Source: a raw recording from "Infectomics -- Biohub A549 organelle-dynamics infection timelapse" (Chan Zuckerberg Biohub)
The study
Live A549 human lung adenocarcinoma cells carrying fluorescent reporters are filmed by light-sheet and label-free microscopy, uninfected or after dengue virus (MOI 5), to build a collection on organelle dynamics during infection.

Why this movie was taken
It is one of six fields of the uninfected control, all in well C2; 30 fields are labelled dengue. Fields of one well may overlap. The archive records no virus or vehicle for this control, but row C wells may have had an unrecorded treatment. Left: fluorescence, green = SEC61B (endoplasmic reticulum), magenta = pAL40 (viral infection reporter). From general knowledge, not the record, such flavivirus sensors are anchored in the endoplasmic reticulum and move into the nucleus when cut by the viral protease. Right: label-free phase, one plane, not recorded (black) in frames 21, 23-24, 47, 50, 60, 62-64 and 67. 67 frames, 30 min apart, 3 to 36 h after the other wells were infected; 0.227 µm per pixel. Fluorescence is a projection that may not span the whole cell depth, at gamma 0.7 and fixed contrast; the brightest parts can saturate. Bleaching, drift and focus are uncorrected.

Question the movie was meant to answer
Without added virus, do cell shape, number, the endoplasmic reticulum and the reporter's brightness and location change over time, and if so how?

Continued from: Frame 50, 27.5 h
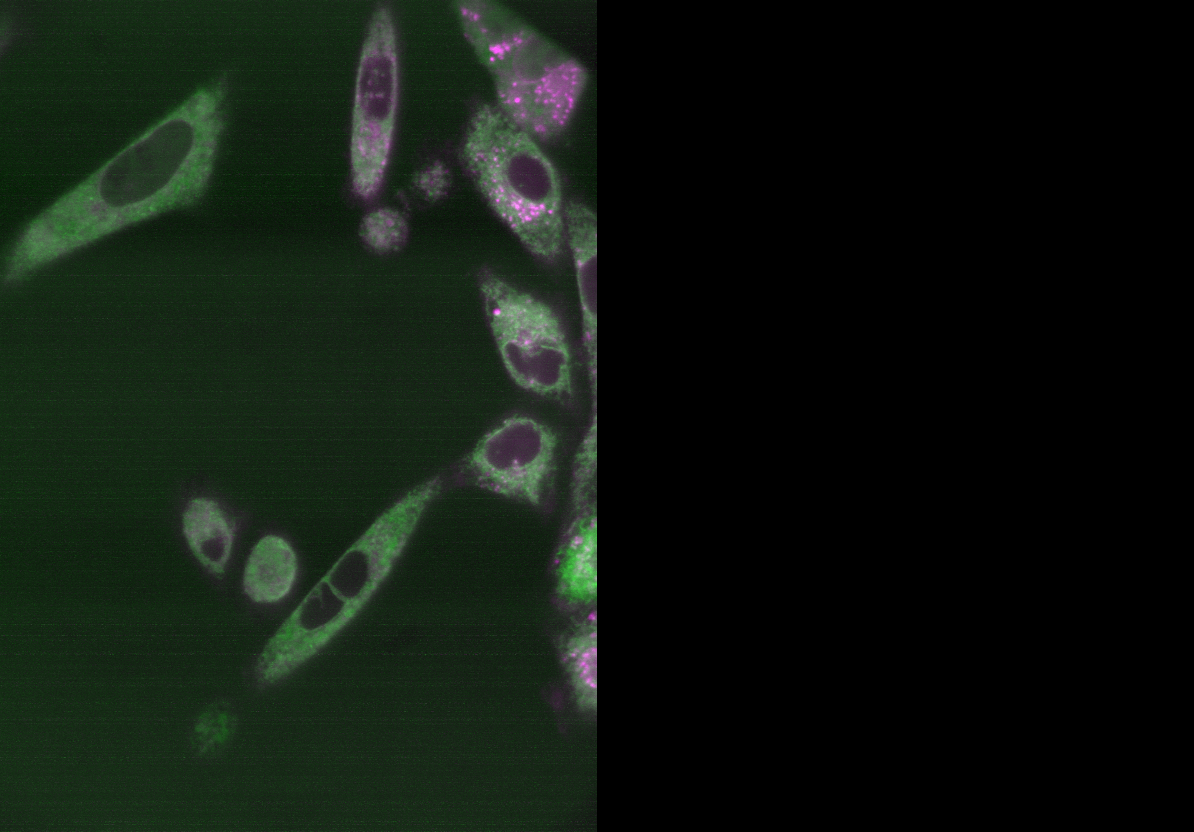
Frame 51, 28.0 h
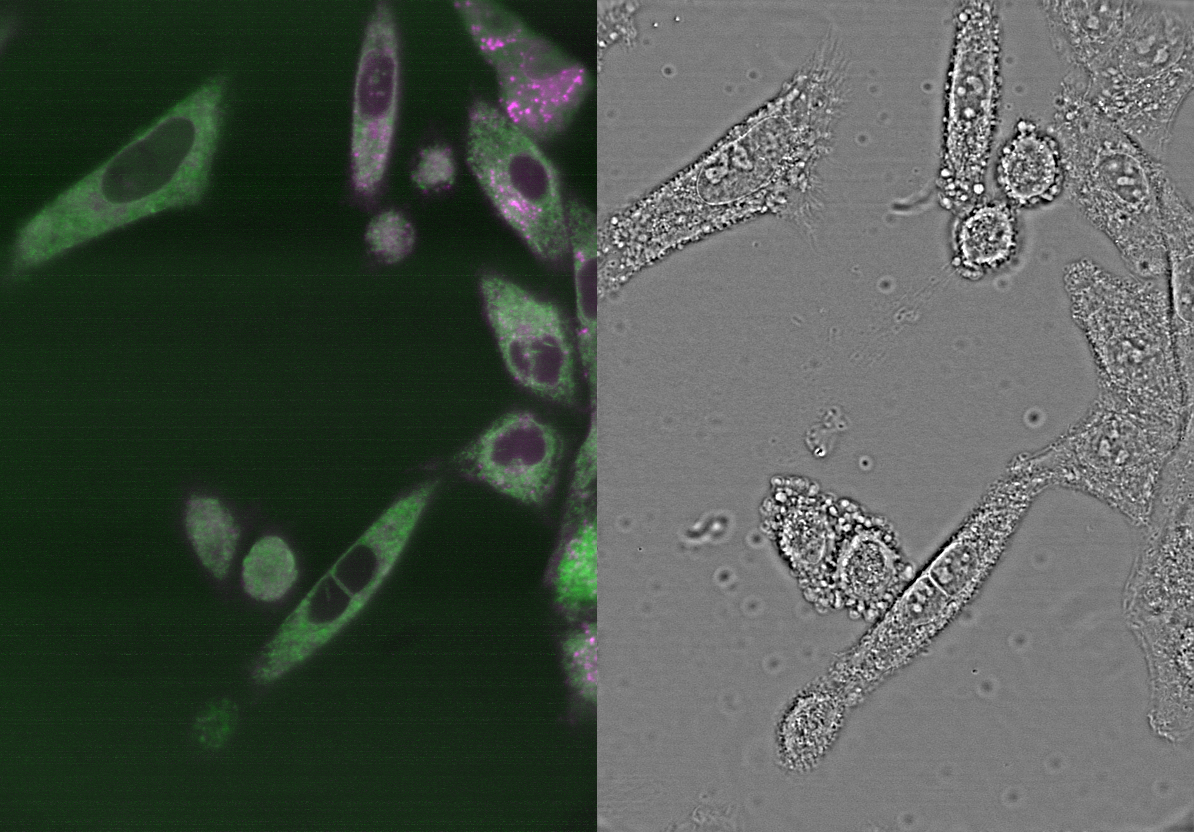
The two newest daughter pairs leave mitosis at different rates. The broad cell's daughters are well into interphase: phase shows them flat and touching each other, with nucleoli in both nuclei, so nuclear rebuilding is advanced. The upper nucleus has lost its deep notch but now contains SEC61B-bearing folds, suggesting the indentation is being remodelled into envelope invaginations. The lower nucleus has become scalloped, and its neck still meets the elongated cell.

The migrating cell's daughters remain round and bleb-edged, with no resolved nuclei. Both are wider in phase than in fluorescence, so the projection probably misses part of each, and a hidden nucleus can't be excluded. Slower re-adhesion probably accounts for the delay.

The compact daughter's notched nucleus is now hidden, probably by overlying ER, as happened in its mother; phase shows both sisters vesicle-edged. The split nucleus keeps its septum. In the top cell, phase nucleoli lie in the same nuclear region as the pAL40 spots, modestly supporting a nucleolar location. No nucleus clearly gains pAL40.

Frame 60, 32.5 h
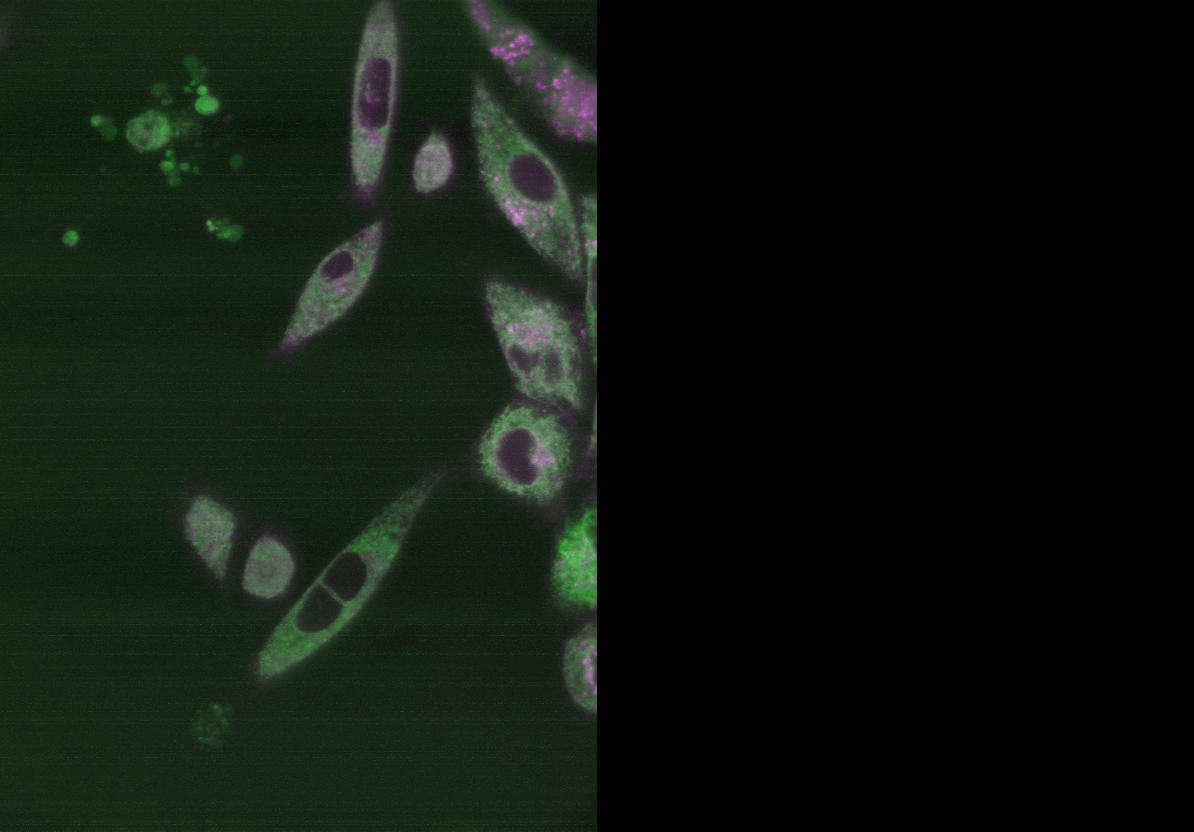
Cell death now enters this uninfected record. The large isolated cell at upper left is still spread at 30.0 h, with an intact oval nucleus, yet by 30.5 h it has collapsed into a cluster of SEC61B-bearing blebs, with fibres left on the substrate; fragments scatter by 32.5 h. So rapid a collapse with vigorous blebbing resembles apoptosis, but without a death marker, the type and trigger (including imaging stress) are unknown. Its nuclear pAL40 was low and did not rise beforehand.

The migrating cell's daughters diverge. The lower one elongates from 30.0 h and shows a clear nucleus by 32.0 h, supporting slow re-adhesion rather than failed mitosis. Its sister stays compact and heavily blebbed, with no resolved nucleus.

The broad cell's daughters keep remodelling their nuclei: the upper is crossed by SEC61B membrane again, and the lower becomes kidney-shaped around pAL40 puncta. The lower rounds its ER at 32.5 h but stays joined to the elongated cell by a thin process that carries pAL40 and almost no SEC61B, so ER withdrew while plasma membrane held the contact. The split nucleus keeps its septum, and no surviving nucleus clearly gains pAL40.

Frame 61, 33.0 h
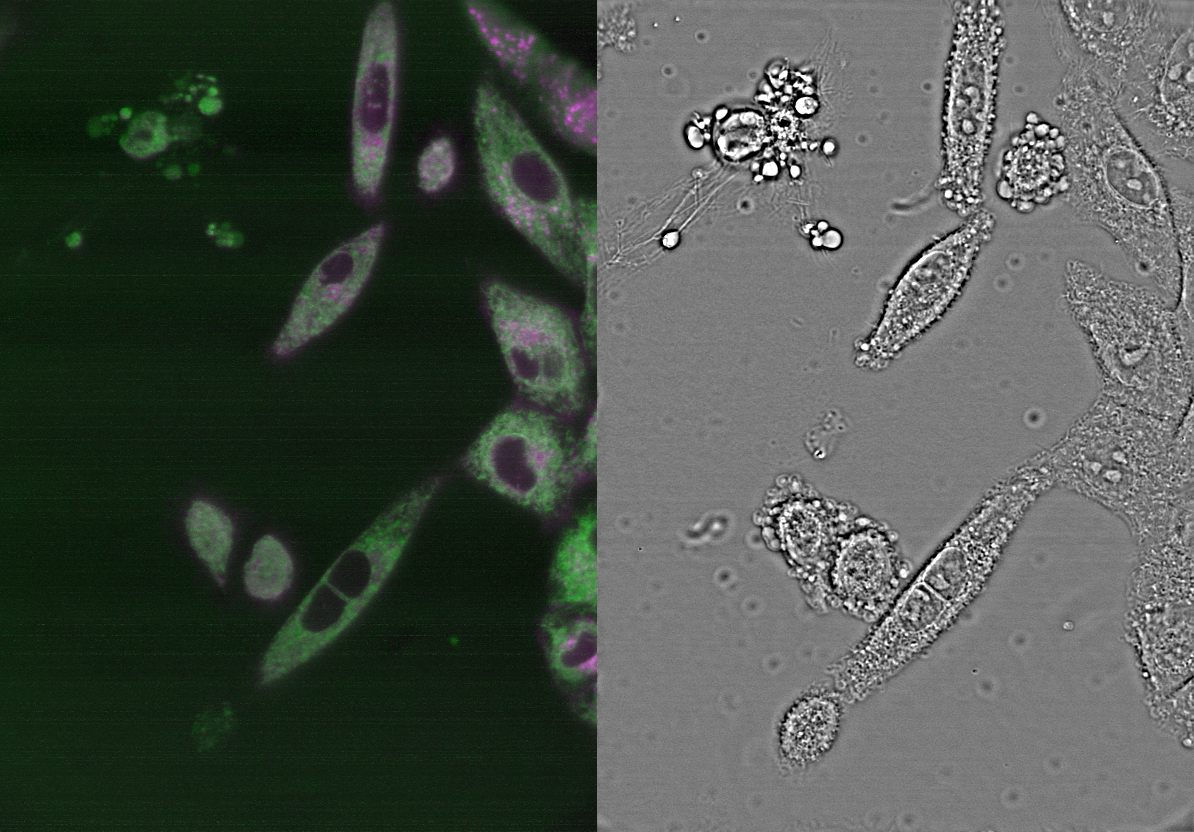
The broad cell's lower daughter stays joined to the elongated cell: phase shows their tips meeting, and the daughter's rounded ER now reaches into a point aimed at that junction, so ER is returning along a thin, SEC61B-poor process that never let go. Its nucleus remains indented beside pAL40 puncta.

The dead cell is a cluster of refractile blebs in phase, with fragments still tethered to adhesion fibres. Its SEC61B-bearing pieces have shifted little, so disintegration has slowed.

The migrating cell's lower daughter touches the top cell in phase, while its sister stays round and ringed with blebs. The small granular cell at the elongated cell's tail is that cell's sister from the second division, still in place since 11.5 h. Its SEC61B is now faint and patchy and its pAL40 almost gone, a fall of several-fold for SEC61B, suggesting failing expression, bleaching or a position mostly outside the projection.

The lowest cell at the right edge spreads, exposing a nucleus flanked or overlain by bright pAL40. Cropping prevents calling this a nuclear rise; no other nucleus clearly gains pAL40.

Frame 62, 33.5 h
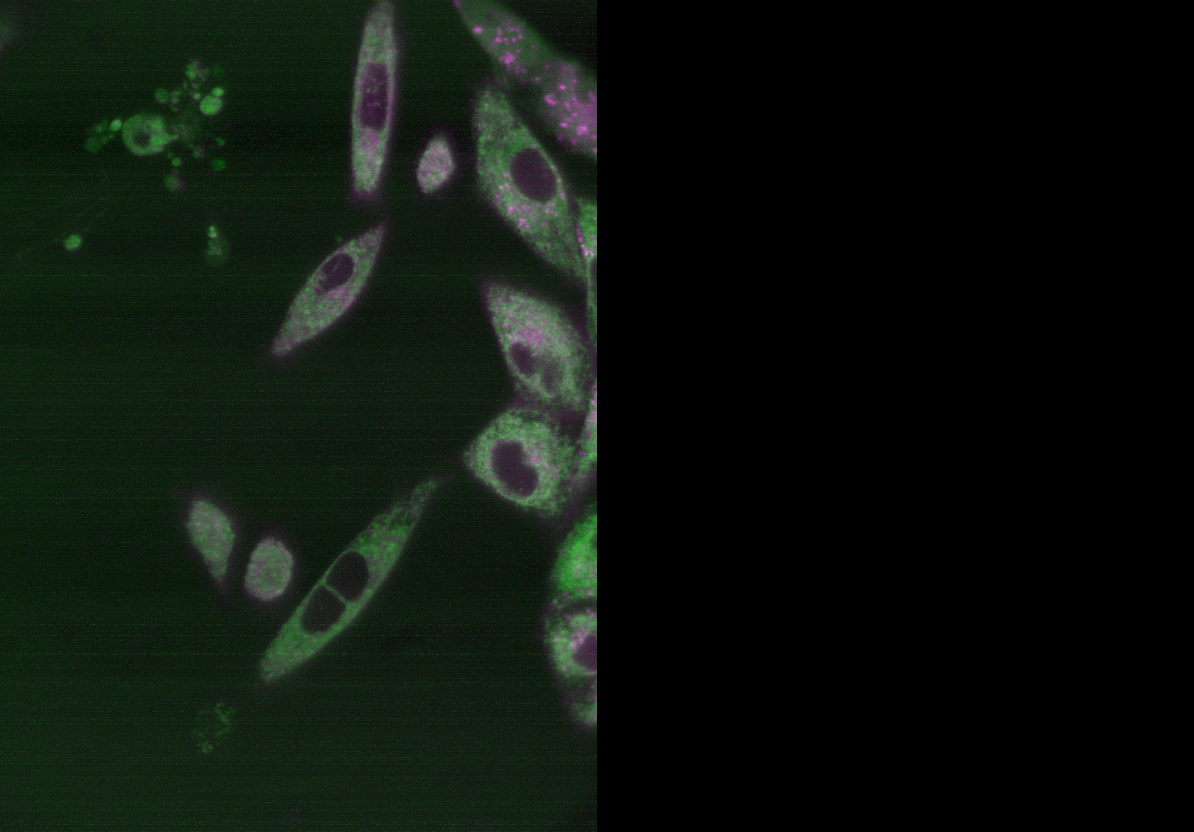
The surviving cells hold their positions while their nuclear envelopes keep changing shape. The broad cell's lower daughter has a more sharply notched nucleus, with granular ER filling the notch, perhaps because a perinuclear organelle cluster presses on a pliable envelope. SEC61B-bearing membrane separates two lobes in its sister's nucleus and now crosses the nucleus of the migrating cell's lower daughter. Folds like these have come and gone, so a small change in sampled depth could reveal them without new infolding. The split nucleus keeps its septum, and the compact daughter's notch is no longer distinct.

The puncta-rich cell at upper right keeps the discrete pAL40 puncta it has carried for hours against diffuse SEC61B, so puncta this bright are a lasting trait of that cell rather than a new response. In the lowest right-edge cell, the bright pAL40 beside the nucleus has faded, weakening a nuclear-rise reading. No other nucleus clearly gains pAL40.

The dead cell's main SEC61B-bearing body persists, while one detached fragment has faded and reshaped, consistent with slow disintegration. Without phase, cell contacts and blebbing can't be checked.

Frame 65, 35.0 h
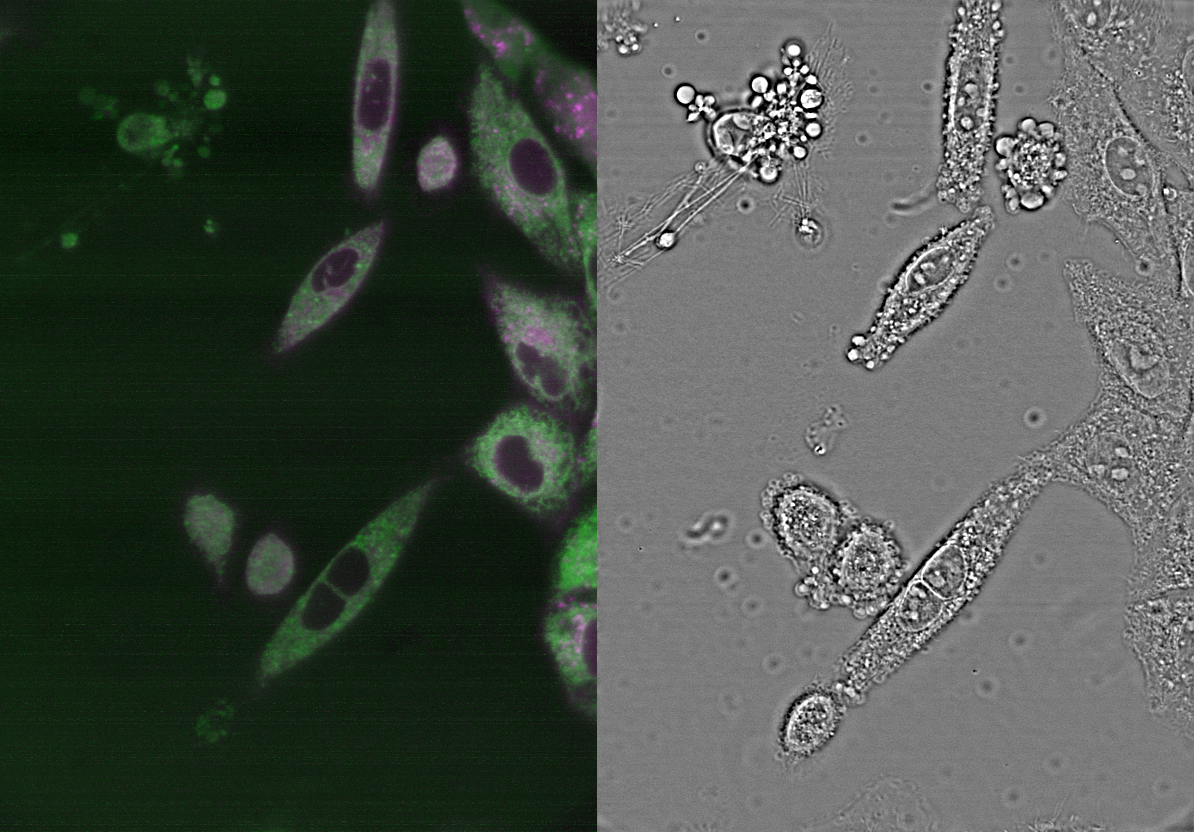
Most surviving cells now hold their shape, so this control shows quiet interphase remodelling with no new division. The migrating cell's lower daughter keeps its SEC61B-bearing nuclear fold through all four time points, suggesting a real infolding rather than sampling flicker. Phase shows it with blebs at its lower end while its upper tip meets the top cell. Its sister remains ringed with large blebs but retains even SEC61B, so whether it is stressed or dying stays open.

The lower daughter of the broad cell keeps its kidney-shaped nucleus within dense ER, and phase confirms a broad junction with the elongated cell that carries little SEC61B. In its sister's nucleus one lobe stays clear at 34.0 h while the other is veiled, and both are distinct by 35.0 h beneath pAL40 puncta, probably through changes in overlying ER or sampled depth.

The dead cell's SEC61B fades while refractile blebs and adhesion fibres persist, perhaps through reporter loss, bleaching or changed focus. No surviving nucleus clearly gains pAL40.

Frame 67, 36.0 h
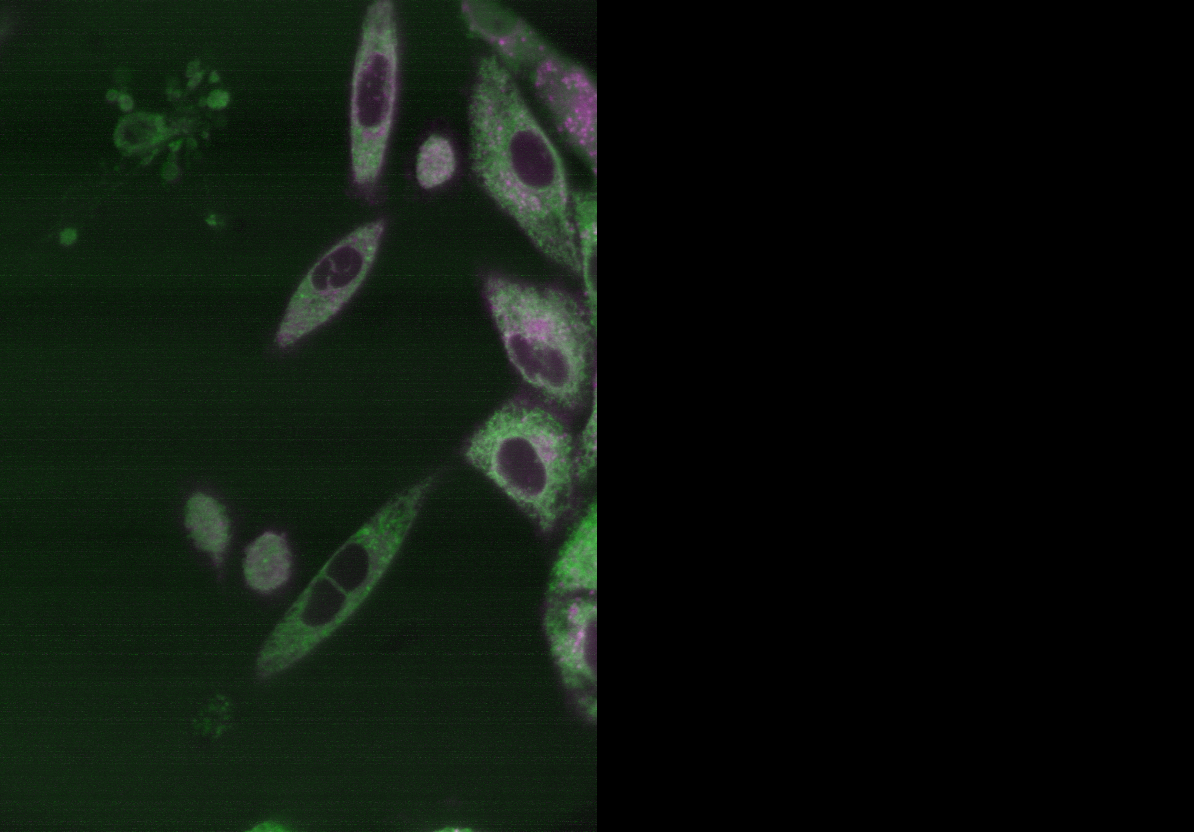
The broad cell's lower daughter is relaxing its nucleus while spreading its ER. The kidney-shaped notch shallows by 35.5 h and gives way to an oval by 36.0 h, as the SEC61B network becomes more angular and reaches into a lower corner. pAL40 puncta stay beside the nucleus, so cell flattening or reduced local pressure could have released the indentation without dispersing them. Its sister's nucleus remains lobed.

The migrating cell's lower daughter retains a branched SEC61B-bearing fold, strengthening a real infolding, and its end blebs have diminished in phase at 35.5 h. Its round sister is still blebbed then. The dead cell's SEC61B keeps falling, to roughly 60% of its level soon after the collapse; living neighbours lose about a quarter over the same hours, so bleaching may explain part of this and reporter loss, decay or changed focus the rest.

ER of cells below the field appears at the edge, consistent with inward spreading. This uninfected record ends with six clearly resolved divisions, one clear death and repeated ER and nuclear reshaping, but no convincing rise in diffuse nuclear pAL40.

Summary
These A549 cells crawl, divide and remodel one continuous ER throughout. Spreading cells push out ruffles carrying pAL40 but little SEC61B, and ER fills them later, as in the migrating cell (12.5–14 h) and the broad cell's arm (14–15 h). An actin-driven front followed by ER moving along microtubules probably explains this. Rounding cells pull in their processes, leave retraction fibres and lose their nuclear outlines; SEC61B-lined nuclei return in most daughters as they respread.

Six divisions are clear: about 3.5–5.0, 10.5–11, 17–18, 20–21 and two by 27 h. The broad cell that divides at 27 h was born in the first division, a complete cycle of about 22.5 h. Recovery varies: its daughters had nuclei by 27 h, whereas one of the migrating cell's daughters had a clear nucleus only by 32 h and its sister never did. Interphase nuclei fold, notch and relax repeatedly. The large isolated cell collapses between 30.0 and 30.5 h in an apoptosis-like death, and its SEC61B-bearing fragments persist, fading, at 36 h.

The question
Partly answered. Shape changes continually, and roughly seven mostly in-frame cells at 3 h become about twelve at 36 h, through division but also movement across the edges. ER extends, compacts and disperses with cell shape and mitosis, without a lasting population-wide rearrangement. Diffuse nuclear pAL40 is present from 3 h and falls: about sevenfold in the isolated cell (3–19.5 h) and migrating cell (3–24 h), but only about twofold in the broad cell's lineage (5.5–26 h). So uneven a fall suggests turnover or loss of expression as well as bleaching, although focus and early saturation also contribute; background steps at 9, 18 and 33 h are instrumental, and fluorescence is blank at 22.5 h. SEC61B falls in several cells. Puncta become less prominent in many cells but persist in others. The only nuclear gain is focal, one punctum in the broad cell. Nuclei outshining their cytoplasm, as in a dengue-labelled field of this plate, are not seen here. One field with a possible unrecorded treatment cannot establish a general baseline.

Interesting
1. The second division gave unequal sisters. The upper kept a partitioned nucleus from 12.5 to 36 h, with nucleoli on both sides in phase. The lower stayed compact at its tail, nearly lost pAL40 and most SEC61B, and was rounding at 35.5 h. Persistence is well supported; displaced cleavage giving one sister two nuclei is a low-confidence guess. Test with a DNA dye, z-stacks and filming every few minutes.

2. One pAL40 punctum moved with the broad cell's nucleus from about 9.5 to 26 h, its contrast rising about fivefold by 20 h, near saturation, then became indistinguishable at mitosis. No extra SEC61B was resolved at it, unlike a transient body on an SEC61B-bearing stalk in the compact cell's nucleus (3.5–5 h). I moderately favour reporter accumulating inside the nucleus over an envelope fold. Such spots could be mistaken for sensor activation. Test with lamin labelling and correlative electron microscopy.

3. Diffuse nuclear pAL40 was weak around the chromosomes in the first mitosis and present in daughter nuclei after the first and sixth. A soluble fragment re-imported without viral protease is plausible (moderate confidence), and would limit sensor contrast; a comparable ER-anchored sensor did not move to the nucleus in mock-infected U2OS cells [PMC9640912]. Test with photobleaching, a cleavage-site mutant and immunoblotting.

